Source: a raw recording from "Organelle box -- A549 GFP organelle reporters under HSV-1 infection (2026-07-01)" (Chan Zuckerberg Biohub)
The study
An imaging collection of live A549 human lung adenocarcinoma cells. Each well carries one GFP-tagged organelle marker and is either uninfected or infected with mCherry-tagged herpes simplex virus 1 (HSV-1) at MOI 3, so that organelles can be followed with and without virus.

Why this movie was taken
It is one of 16 fields from infected well B5; nine uninfected control fields come from well A5. It was not chosen for what it shows, and fields of one well may overlap. Top left: GFP-tagged G3BP1, a marker for stress granules, as a maximum projection that may not span the cells' whole depth. Top right: label-free phase, one plane. Bottom left: the virus's mCherry, which reports infected cells, one plane. Bottom right: Hoechst (DNA), one plane. Spinning-disk confocal, 0.351 µm per pixel. Seven frames, at 0, 3, 6, 9, 12, 15 and 18 h after virus was added; cells can move, divide or detach unseen between frames. Contrast is fixed, fluorescence is shown with gamma 0.7, and the brightest parts can saturate. Bleaching, drift and focus are not corrected.

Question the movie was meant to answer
Do the distribution of G3BP1, cell shape, viral mCherry and DNA staining change over 18 h after adding HSV-1, and if so when and in which cells?

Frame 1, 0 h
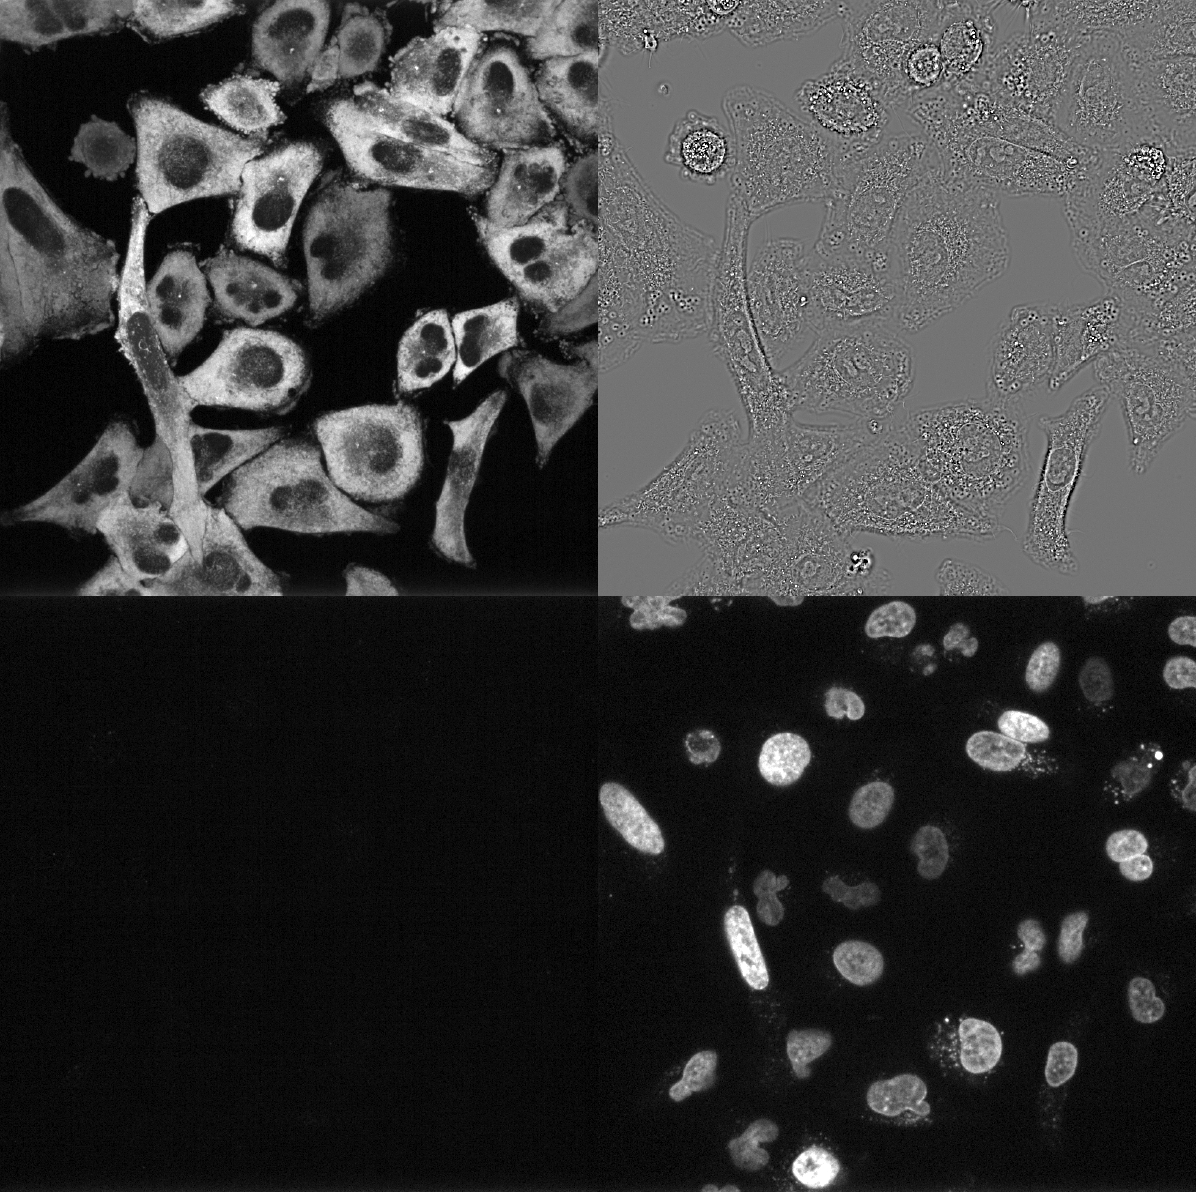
These A549 lung carcinoma cells start without an obvious stress response: G3BP1 is spread through the cytoplasm and largely excluded from the nuclei, although translation itself is not measured here. G3BP1 is an RNA-binding protein. In other work, when stress kinases such as PKR phosphorylate eIF2α and initiation stalls, untranslated mRNA accumulates and G3BP1 condenses with it into stress granules. HSV-1 delivers its DNA to the nucleus, transcribes it in waves and makes double-stranded RNA that can trigger PKR, but viral proteins such as ICP34.5, Us11 and vhs restrain that response (PMC12011305). The experiment therefore asks whether infected cells form granules or keep G3BP1 dispersed as the virus takes over the nucleus and cell shape.

At virus addition no cell shows mCherry above background, as expected before viral gene expression. Most cells are flat and spread, some elongated, with gaps between them. A few carry small G3BP1 specks near the nucleus; uninfected fields show similar specks, so these belong to the baseline. G3BP1 level varies between cells, probably reflecting uneven tag expression. Many nuclei are lobed or paired and differ in Hoechst brightness, and a few cells are already rounded, so neither feature alone can later be blamed on the virus. Hoechst specks beside some nuclei are possibly dye in lysosomes or DNA debris.

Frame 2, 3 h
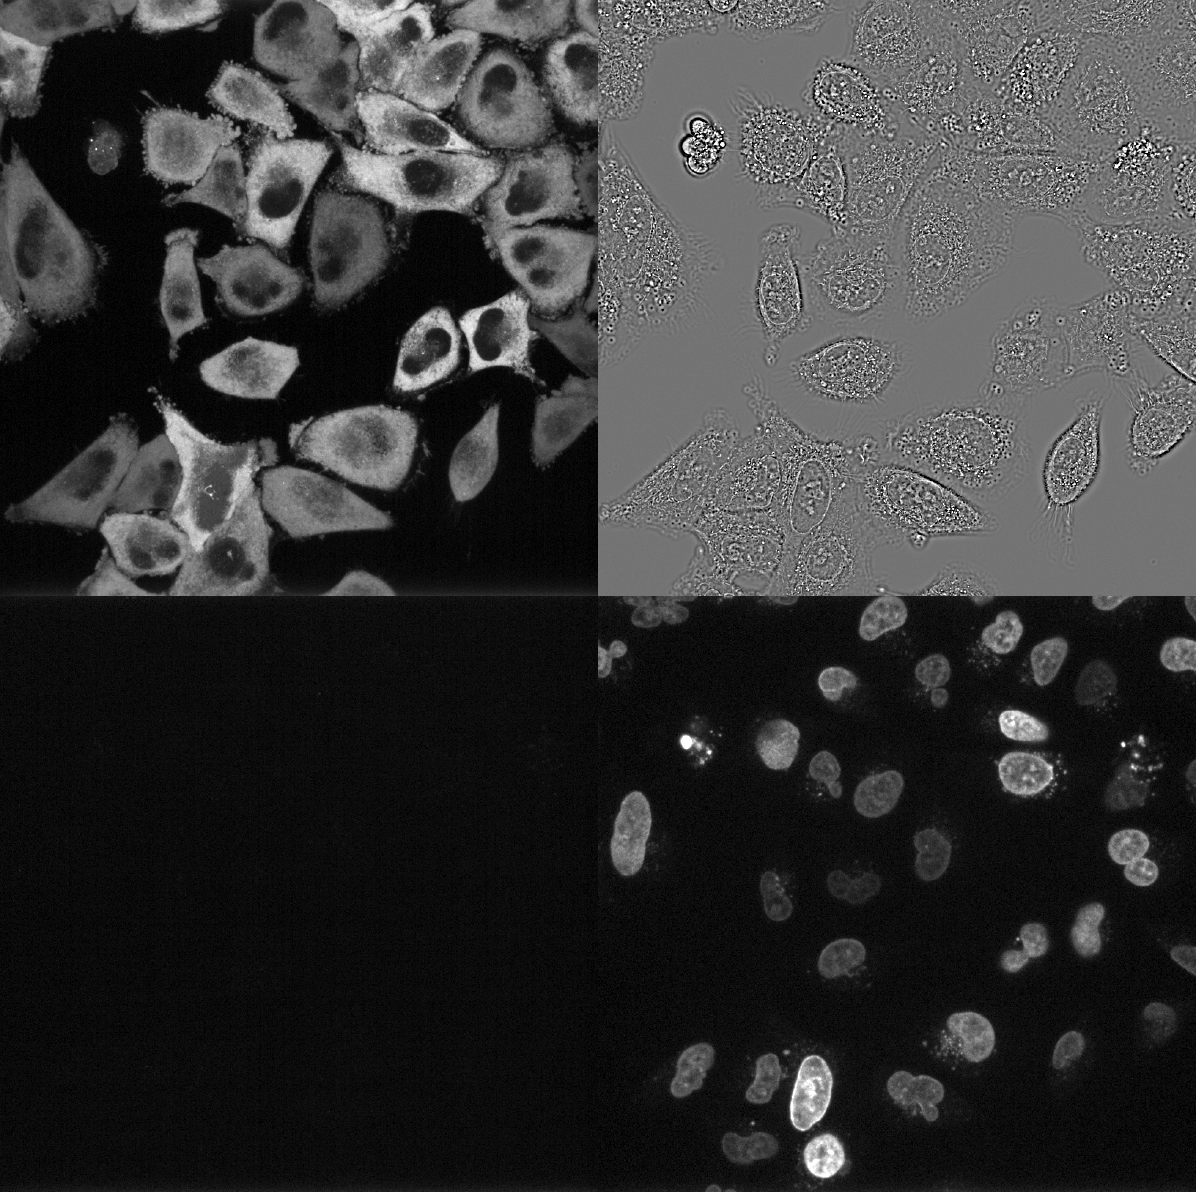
Several cells pull in and lose spread area before any viral mCherry rises clearly above background, so this frame cannot yet show which cells are infected. The area covered by cells falls from about 61% to 56% of the field. The long, bright-nucleus cell has moved its whole body into the lower cluster, its nucleus travelling about 50 µm, the isolated spindle cell has shortened and left thin retraction fibres, and a broad upper-left cell has become compact with a ruffled edge. The contractions probably reflect weakened adhesion and actomyosin contraction. Uninfected fields gained covered area over the same hours, so virus entry or early gene expression is a likelier cause than migration or routine handling, although well differences are not excluded.

G3BP1 stays dispersed, with no wave of stress granules. Its nuclear exclusion looks weaker in compact cells, probably because thicker cytoplasm overlies the nucleus in the projection. The bright curled strand at the long cell's nucleus was already faintly present at 0 h, so it is not clearly a new response.

The cell already rounded at 0 h now has lobed blebs, compact Hoechst fragments and a few G3BP1 specks. It is probably dying by apoptosis that may predate infection.

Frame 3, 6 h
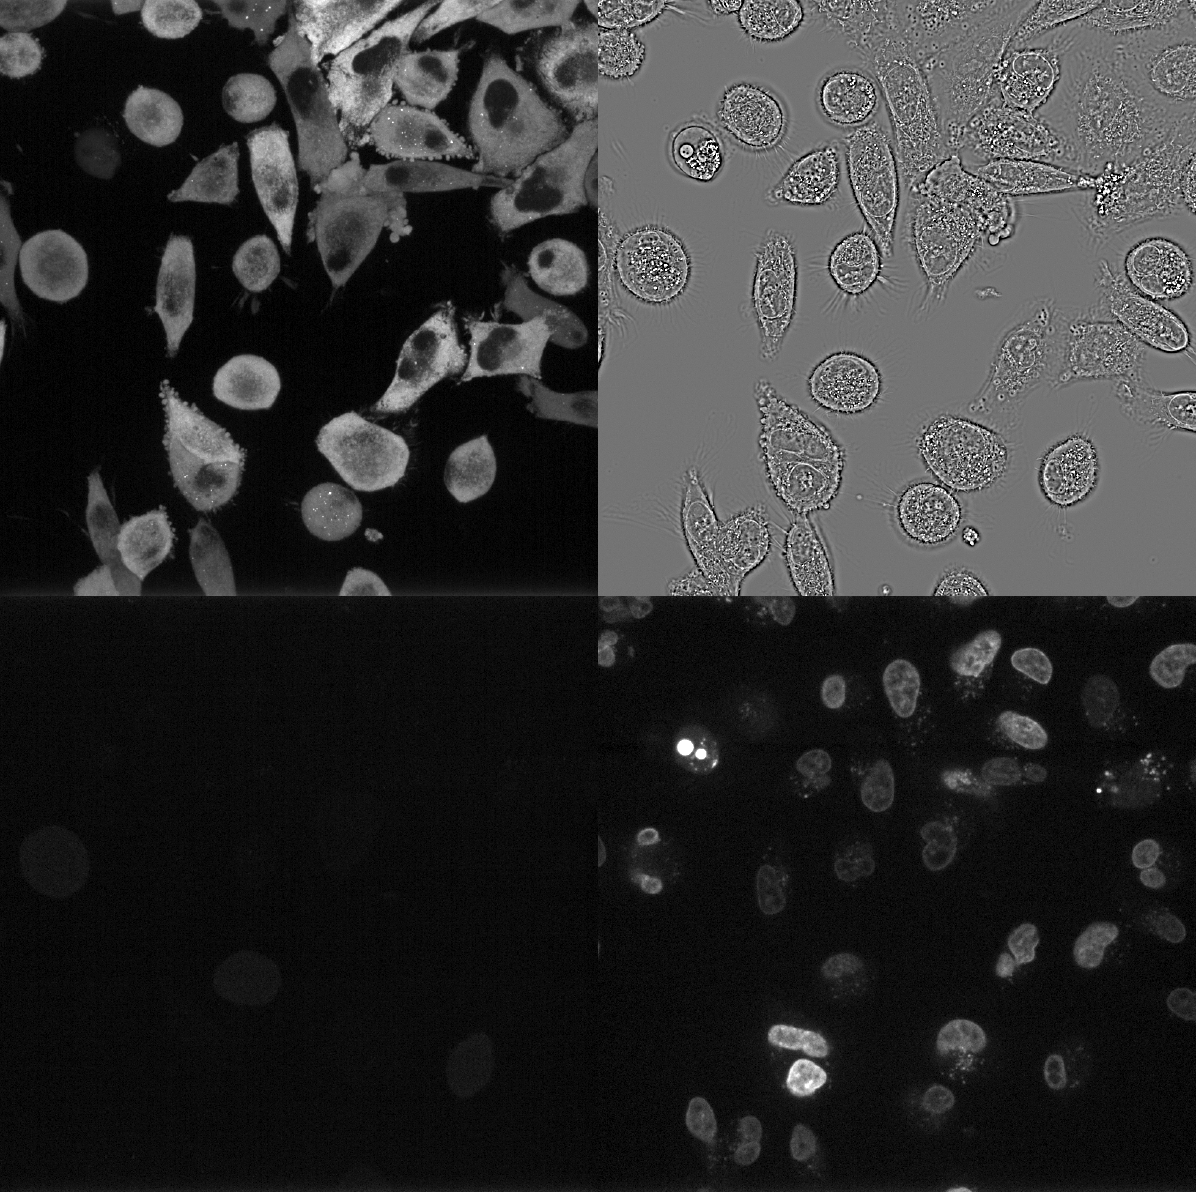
Viral gene expression has become detectable, and rounding has spread well beyond the cells that show it. Faint mCherry fills three rounded or compact cells: the large cell at the left, the central isolated cell and the former spindle cell. A weaker trace is present in the blebbing angular cell above the centre, the small central cell and a cell at the bottom edge. This makes infection a likelier cause of the spindle cell's earlier shortening. Many other cells with no clear reporter have also rounded, some trailing retraction fibres, and cells now cover only about 40% of the field, while many upper-right cells stay spread. Uninfected fields kept spreading, so early infection below reporter detection is the better explanation, probably through cytoskeletal and adhesion remodelling.

G3BP1 stays smooth in the three clearest mCherry-positive cells. Discrete G3BP1 puncta instead appear in a few reporter-negative cells, including a rounded lower cell and a blebbing upper one. They could be stress granules, perhaps in early or abortive infection; viral suppression could explain the smooth cells, but three are too few to show it.

Hoechst already forms rims around dimmer interiors in the small nuclear profiles of the left and former spindle cells, a possible start of chromatin displacement, though rounding also shifts the plane. The central nucleus is dim. The dying cell's compact chromatin balls support apoptosis.

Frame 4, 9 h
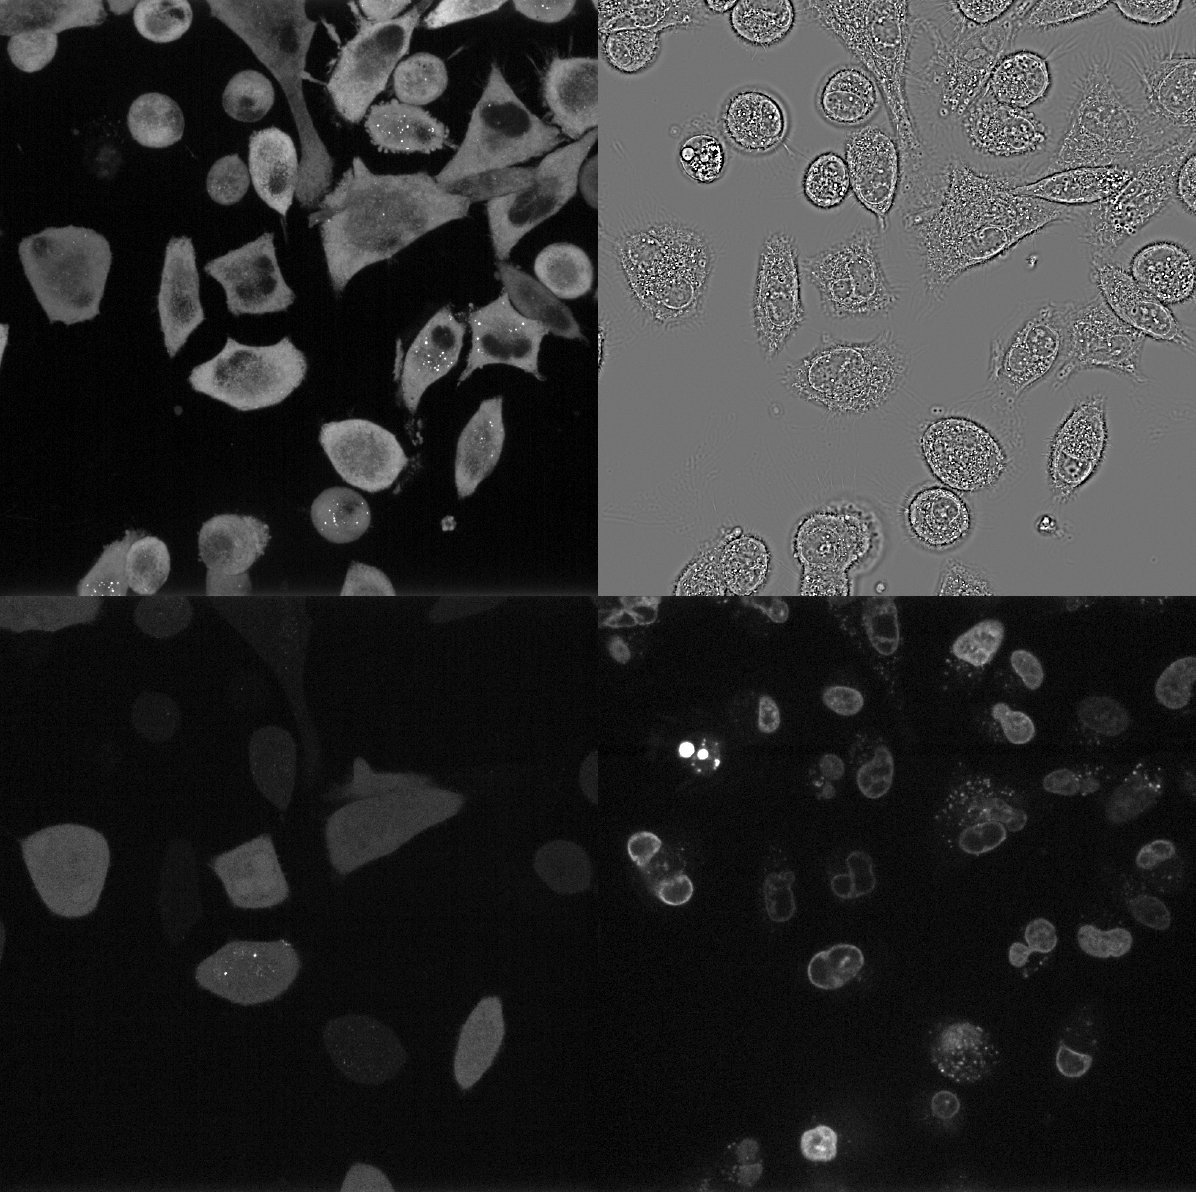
The virus is now well into expression in many cells, and several of the most strongly reporting ones have re-spread. mCherry has brightened in the three earlier positive cells and risen from a trace in others, including the large triangular cell and the small central cell. The left, central and small cells have flattened and regained angular edges, so early rounding is reversible here, probably through renewed adhesion, and is not the final cytopathic collapse. This is confined to some cells: total covered area is still slightly falling, to about 36% of the field, as others remain round.

In several positive cells Hoechst now clearly outlines nuclei with dim interiors. In other work, HSV-1 replication compartments expand as host chromatin moves to the nuclear edge (PMC6832731); that probably explains this, though flattening also brings nuclei into the plane. The central cell also gains its first small mCherry specks. G3BP1's nuclear exclusion is clearer in flattened cells, supporting the thickness explanation.

G3BP1 puncta are now prominent in two neighbouring reporter-negative cells at the right, have appeared in another at the bottom edge, and persist in the rounded lower cell and the blebbing upper one. Most positive cells remain largely smooth, consistent with viral suppression, but the strongly positive spindle cell has gained a few specks, so smoothness is not absolute.

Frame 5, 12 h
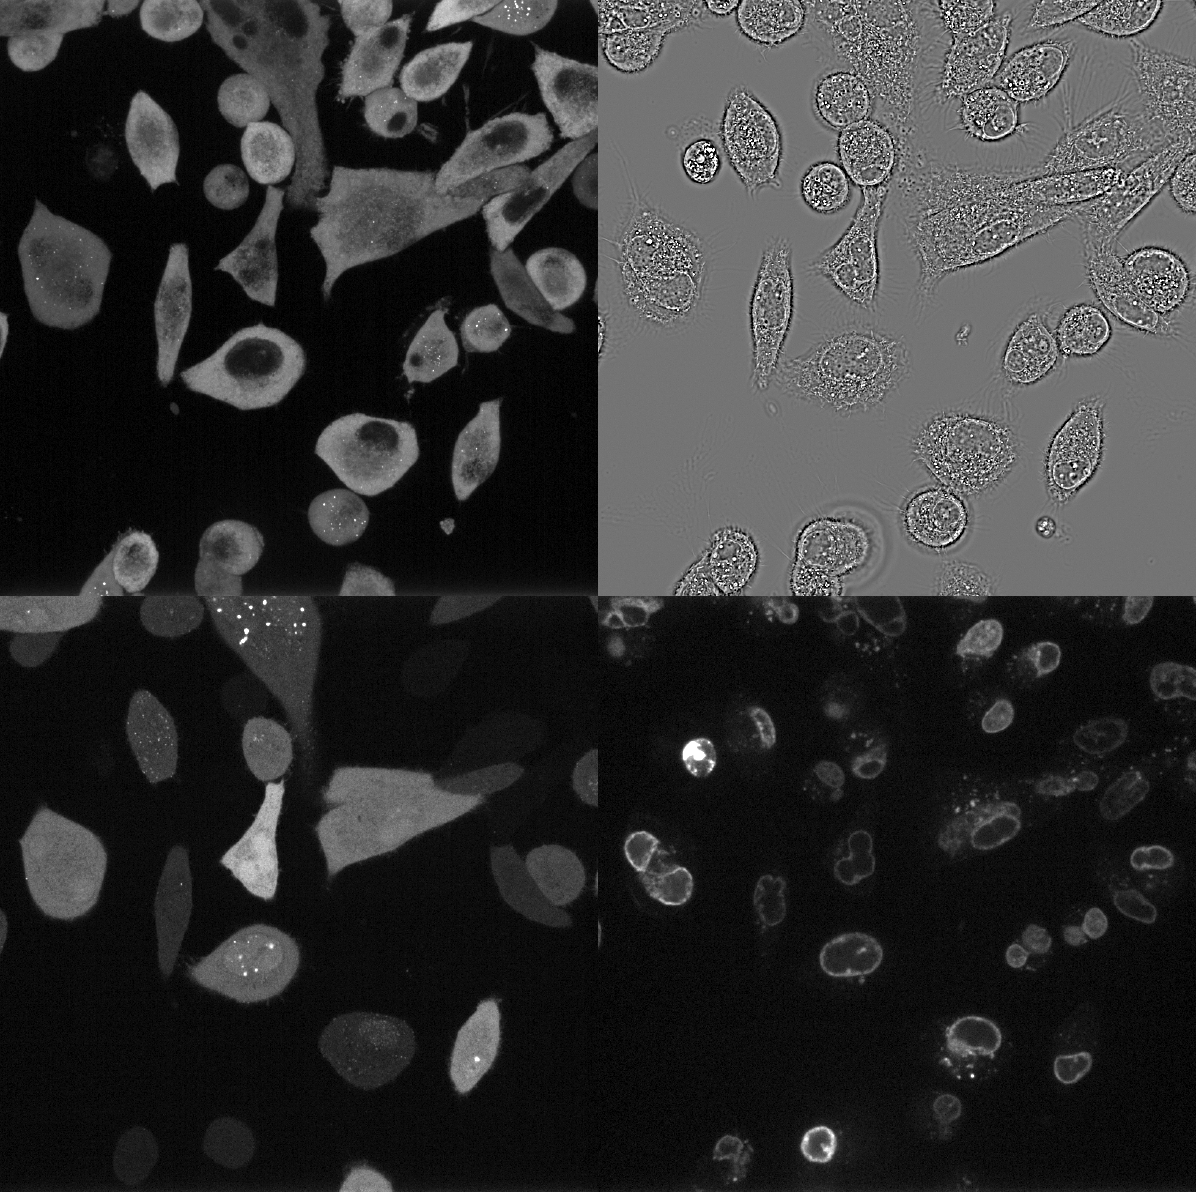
Viral gene expression is accelerating and reaching more cells, while several infected cells keep re-spreading. The small central cell has stretched into an elongated form and now carries the most mCherry. The rounded upper-left cell has become a spindle, and the cell above the rounded lower one has flattened.

mCherry also gathers into bright puncta in the long upper cell and the central cell, where a few faint specks were present before, and into finer ones in the upper-left and large lower cells. G3BP1 shows almost no matching puncta, so these are not G3BP1-containing stress granules; they may be viral assembly sites or vesicles holding reporter. In the central cell they overlie a nucleus brighter in mCherry than its cytoplasm.

Hoechst rims around dim interiors are clearer in several positive cells and have appeared in the large lower cell, strengthening the case for chromatin displaced by replication compartments.

The two right-hand G3BP1-punctate cells have contracted, one into a ball, and their puncta are smaller or less obvious. They and the still-punctate lower cell remain reporter-negative. Strong reporters mostly stay smooth, although the left cell has gained a few specks, consistent with incomplete viral suppression.

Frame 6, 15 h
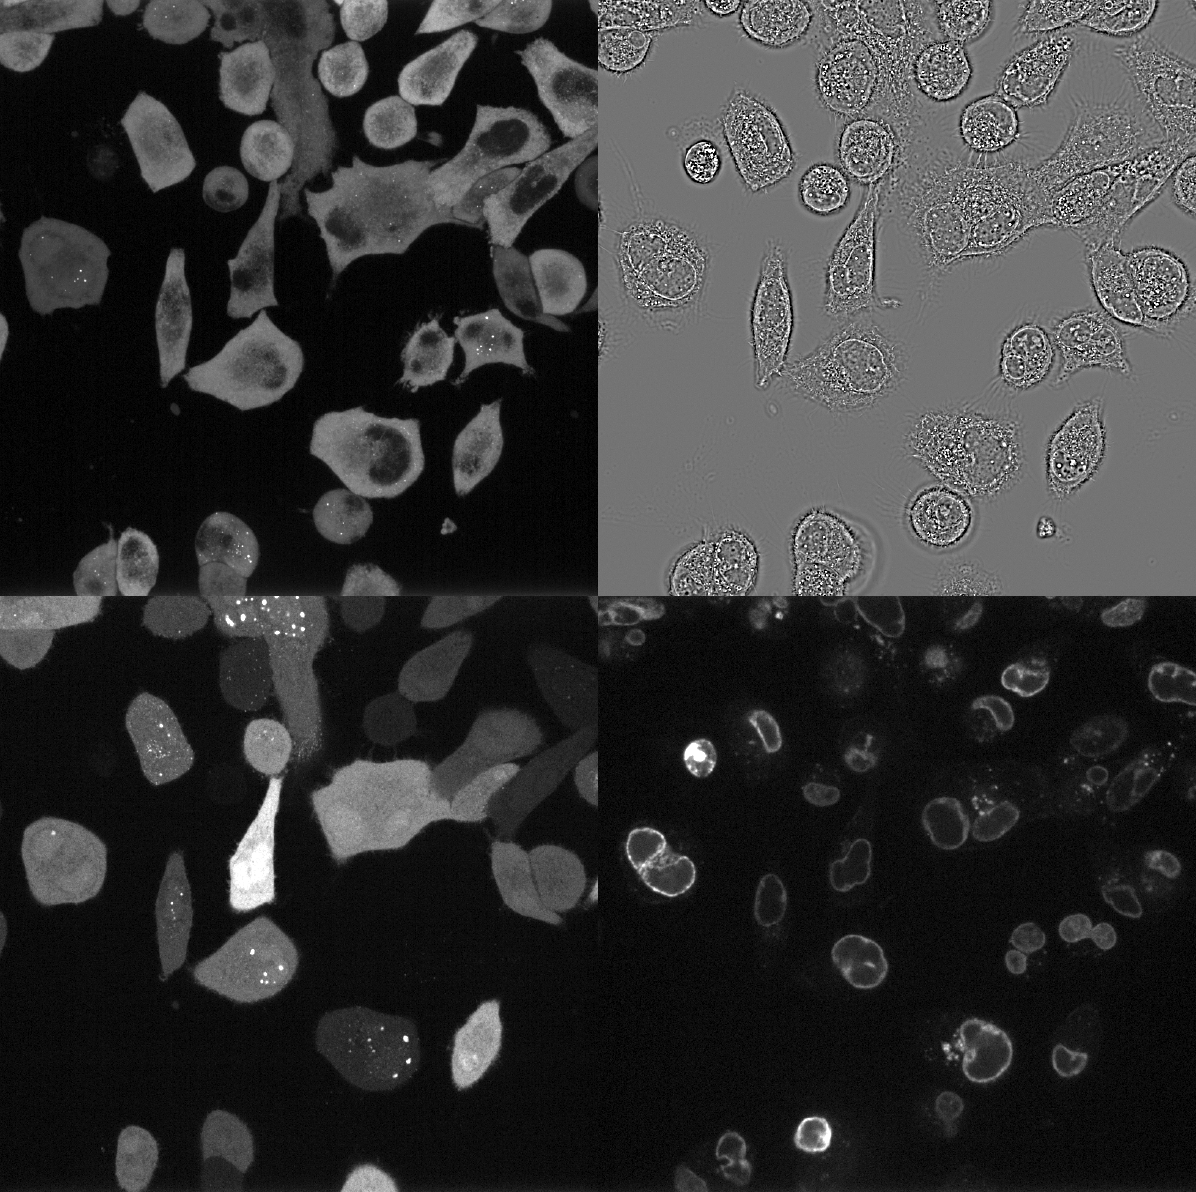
Viral expression has spread to most cells but is unequal, probably because infection began or progressed at different times. The small central cell is saturating mCherry, while several upper-right cells that were barely detectable at 12 h now report clearly. Bright mCherry puncta have also appeared or grown in the narrow spindle, the upper-left cell and the large lower cell. The triangular cell's nuclei hold more mCherry than its cytoplasm, suggesting the tagged product accumulates there.

The large lower cell's nucleus has enlarged: its Hoechst outline grew from about 230 to 370 µm² in this plane, and the G3BP1-free area widened with it. This exceeds its roughly 270 µm² at 0 h, so re-flattening alone is a weaker explanation; expanding replication compartments, known to accompany nuclear swelling (PMC6832731), probably contribute. More upper-right nuclei now show rims.

G3BP1 remains mostly dispersed. The right-hand ball has re-spread with prominent puncta and stays reporter-negative, so its rounding was reversible, while its neighbour has lost nearly all its puncta. A bottom cell, however, gained G3BP1 puncta while its mCherry rose and its Hoechst rim stayed bright, so puncta are not confined to reporter-negative cells. An uninfected field also has one puncta-filled cell at this time, so puncta need not mean infection; whether they are stress granules remains untested.

